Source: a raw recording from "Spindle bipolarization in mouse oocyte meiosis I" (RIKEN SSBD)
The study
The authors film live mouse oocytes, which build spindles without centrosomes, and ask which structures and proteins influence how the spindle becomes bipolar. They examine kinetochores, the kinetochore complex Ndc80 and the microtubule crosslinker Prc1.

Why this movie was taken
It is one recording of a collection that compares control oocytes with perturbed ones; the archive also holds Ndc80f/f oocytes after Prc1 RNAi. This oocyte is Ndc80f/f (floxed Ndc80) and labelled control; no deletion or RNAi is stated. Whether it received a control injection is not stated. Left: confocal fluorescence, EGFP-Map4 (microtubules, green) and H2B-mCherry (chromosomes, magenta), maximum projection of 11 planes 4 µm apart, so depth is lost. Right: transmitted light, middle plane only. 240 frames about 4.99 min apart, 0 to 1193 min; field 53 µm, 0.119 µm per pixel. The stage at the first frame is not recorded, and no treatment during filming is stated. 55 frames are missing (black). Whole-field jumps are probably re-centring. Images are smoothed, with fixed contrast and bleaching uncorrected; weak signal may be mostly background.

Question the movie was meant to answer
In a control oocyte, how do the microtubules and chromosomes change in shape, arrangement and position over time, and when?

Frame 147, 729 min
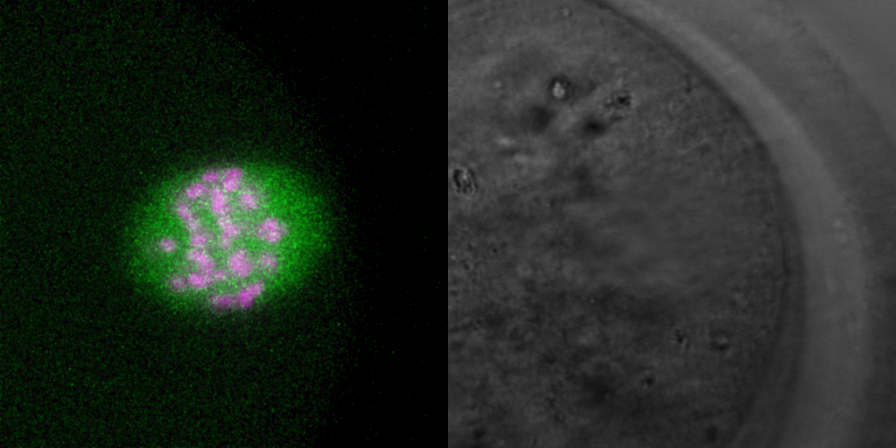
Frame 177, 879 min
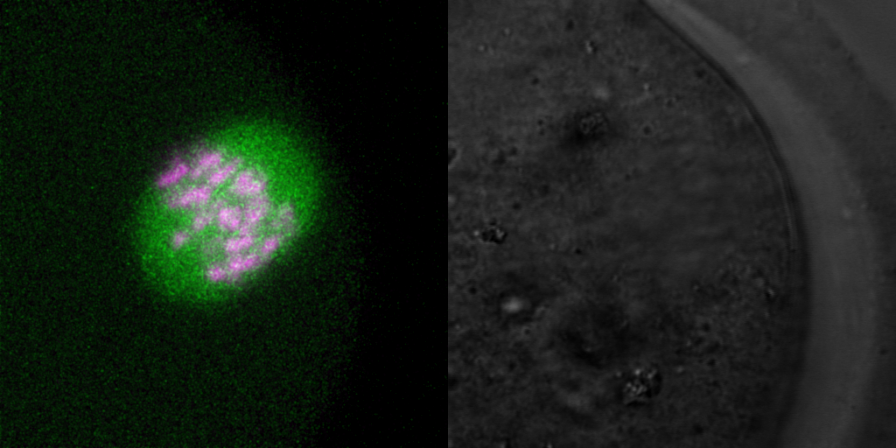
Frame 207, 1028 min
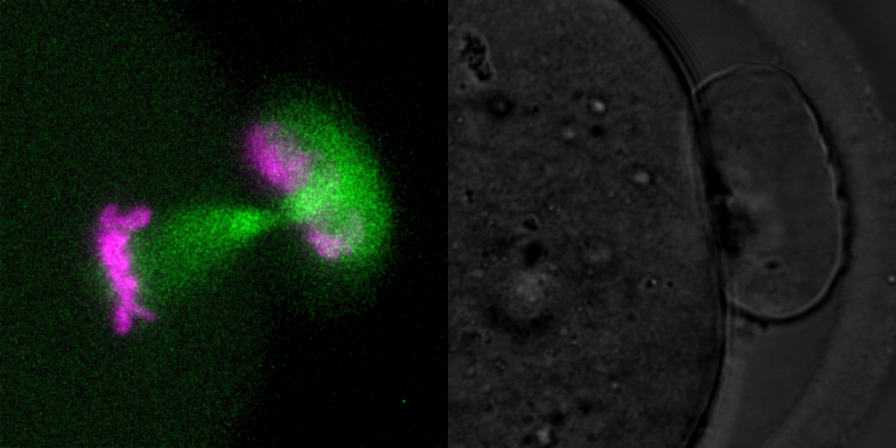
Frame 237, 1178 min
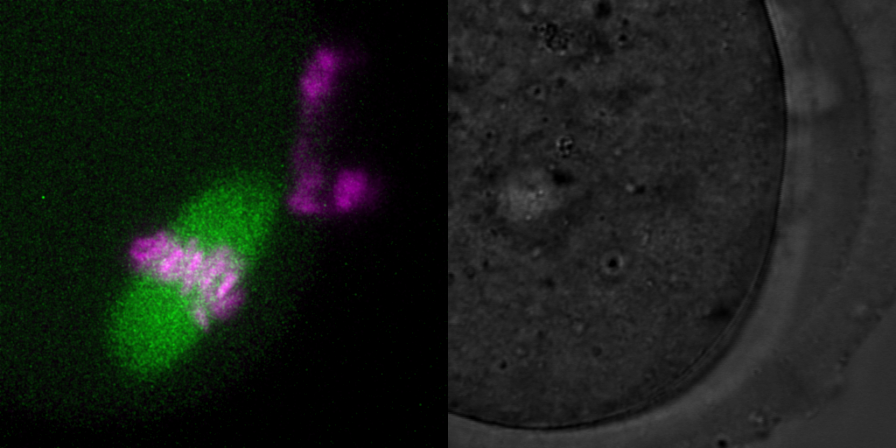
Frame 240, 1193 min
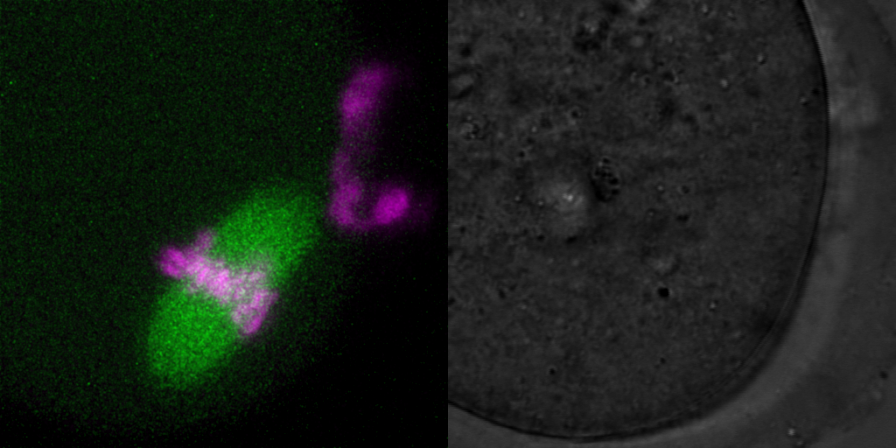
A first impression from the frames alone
The second spindle elongates before its chromosomes align, the reverse of meiosis I. Frames: in meiosis I the bivalents form a belt across the microtubule ball by 235 min (still there at 270 min), and the spindle is elongated only at 299 min. In meiosis II the Map4 mass is already long at 1053 min, with the chromosomes strung along its long axis. At 1088 min the spindle is elongated while chromosomes still lie at both ends and one projects from its side; a plate is present by 1178 min. Inference: meiosis II bipolarity may depend less on a chromosome or kinetochore belt. The compact row left by anaphase may seed an elongated array whose poles form at the row ends, with congression later. This bears on the study's question about kinetochores, Ndc80 and Prc1, and the notes report the speed difference but not this reversal of order. Projection could hide an earlier belt or misstate the axis.

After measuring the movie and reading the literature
Second egg spindle lengthens before chromosomes line up
In the one mouse egg filmed through both divisions, the first spindle became lastingly long only after its chromosomes had formed a belt, while the second grew long with chromosomes strung along it and gathered most of them about 55 minutes later, a difference that is largely already published.

The decisive tests, 3D stacks of several control oocytes and removal of Ndc80 or Prc1 after meiosis I, cannot be run here. Everything below about meiosis II rests on one oocyte, seen as a maximum projection.

In that oocyte (1 of 1) lasting elongation and chromosome gathering occur in opposite orders in the two divisions. In meiosis I the chromosomes form a band by 230-235 min around a nearly round microtubule mass. At 240-250 min the band is edge-on and the mass is not longer along its normal, so elongation is not hidden. The mass passes the paper's cut-off, used here in 2D, at 279 min. In meiosis II new Map4 appears on both sides of the egg's chromosome row from about 1018 min, and the array passes its stricter cut-off at 1048-1053 min. Chromosomes are then spread twice as far along it as across. Most gather near 1103 min, about 55 min later; the last joins around 1153 min, judged by eye.

Three results narrow the claim. The meiosis I mass was briefly long at 50-80 min, with chromosomes along it, before collapsing into a ball, so only lasting elongation follows the belt. Late ratios are noisy: a straggler, the image edge and the overlapping polar body lift them above 1 again. And the Prc1-depleted oocyte passes the meiosis I cut-off before a firm band is seen, in sparse sampling.

Projection cannot make a ball look long, but a disc seen edge-on could mimic the array in the first 15 min. It does not explain 1073-1088 min, when chromosomes still lie toward both ends of an array whose axis continues into the final spindle.

The causal reading is untested here. That meiosis II bipolarity needs kinetochores little is the source paper's own conclusion from Ndc80-deleted oocytes. The idea that the anaphase row seeds the poles fits the initial axis only: it starts along the row, then swings about 70 degrees and ends about 25-30 degrees from the old axis.

The central fact is already printed. Kouznetsova et al. tracked six oocytes and found no belt at prometaphase II, unlike meiosis I, chromosomes reaching about as far as the poles of a 33 µm spindle, and congression afterwards (PMC6680117). Belt before elongation in meiosis I is also established (PMC12457643). What remains is live microtubule timing and an initial row-parallel axis in one egg, so interest is low.

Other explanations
1. Edge-on disc in the maximum projection, about 10% for 1043-1058 min only. A flat slab on both faces of an edge-on chromosome plate would look long. Not excluded for those frames. Against it later: the long axis is followed continuously into the final spindle, and chromosomes still lie out to both ends at 1073-1088 min.
2. Meiosis I elongation hidden along the viewing direction, under 5% at 240-250 min: the belt is edge-on, so its normal is in the image, and Map4 is not long there. Before 230 min, with no band seen, it is not excluded.
3. Not a true reversal, since meiosis I also had a long mass with chromosomes along it at 50-80 min. Real and against the simple claim; but that mass is irregular, tied to one bright patch at one end, and collapses to a ball, so lasting elongation still follows the belt.
4. Leftover midzone, under 3%: the array grows on the far side of the row, almost perpendicular to the midzone.
5. Oocyte-to-oocyte variation: open, n = 1. 3D tracking of 6 oocytes in PMC6680117 reports the same no-belt, then-congress course.
6. Chromosomes carried poleward from a congregated start (published) rather than left in place by the row (appearance here): not separable in 2D at 5-min steps.

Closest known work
PMC6680117 (passages opened): nearest. 3D tracking in 6 mouse oocytes: no equatorial ring/belt at prometaphase II, contrasted with MI; most chromosomes 6-7 µm and a few up to 15 µm from the centre, about the distance to the pole; prometaphase II spindle 33 +/- 4.3 µm; prometaphase with congression 70 +/- 20 min. Same: long spindle, scattered chromosomes, no belt, later plate. Differs: microtubules from fixed cells; chromosomes start congregated and move poleward; no axis set by the anaphase row in the passages read. Left as new: only live microtubule timing and the initial row-parallel axis, in one oocyte.
PMC12457643 (passages opened): belt on a spherical spindle, then KIF11-driven elongation in MI; no MII comparison found.
PMC7253481 (passages opened): see above.
PMC11442388 (passages opened): prometaphase II congression and Aurora B/C; not this order.
PMC2664963 (abstract only): kinetochore-free DNA beads induce bipolar spindles in mouse eggs.

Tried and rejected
Merged-object ellipses at 1028-1038 min and connected-component chromatin axes after scatter were discarded. Nearest-object assignment of chromatin reproduces the early ratios but fails once the polar body overlaps (about 1153 min on). Two separate microtubule sheets beside the row: suggested by enlarged frames, but profiles show shoulders and at most a very shallow dip, so not claimed. A lasting perpendicular turn of the spindle, claimed in my first draft, is withdrawn: the final axis is about 25-30 deg from the midzone. Prc1 RNAi contains no meiosis II.

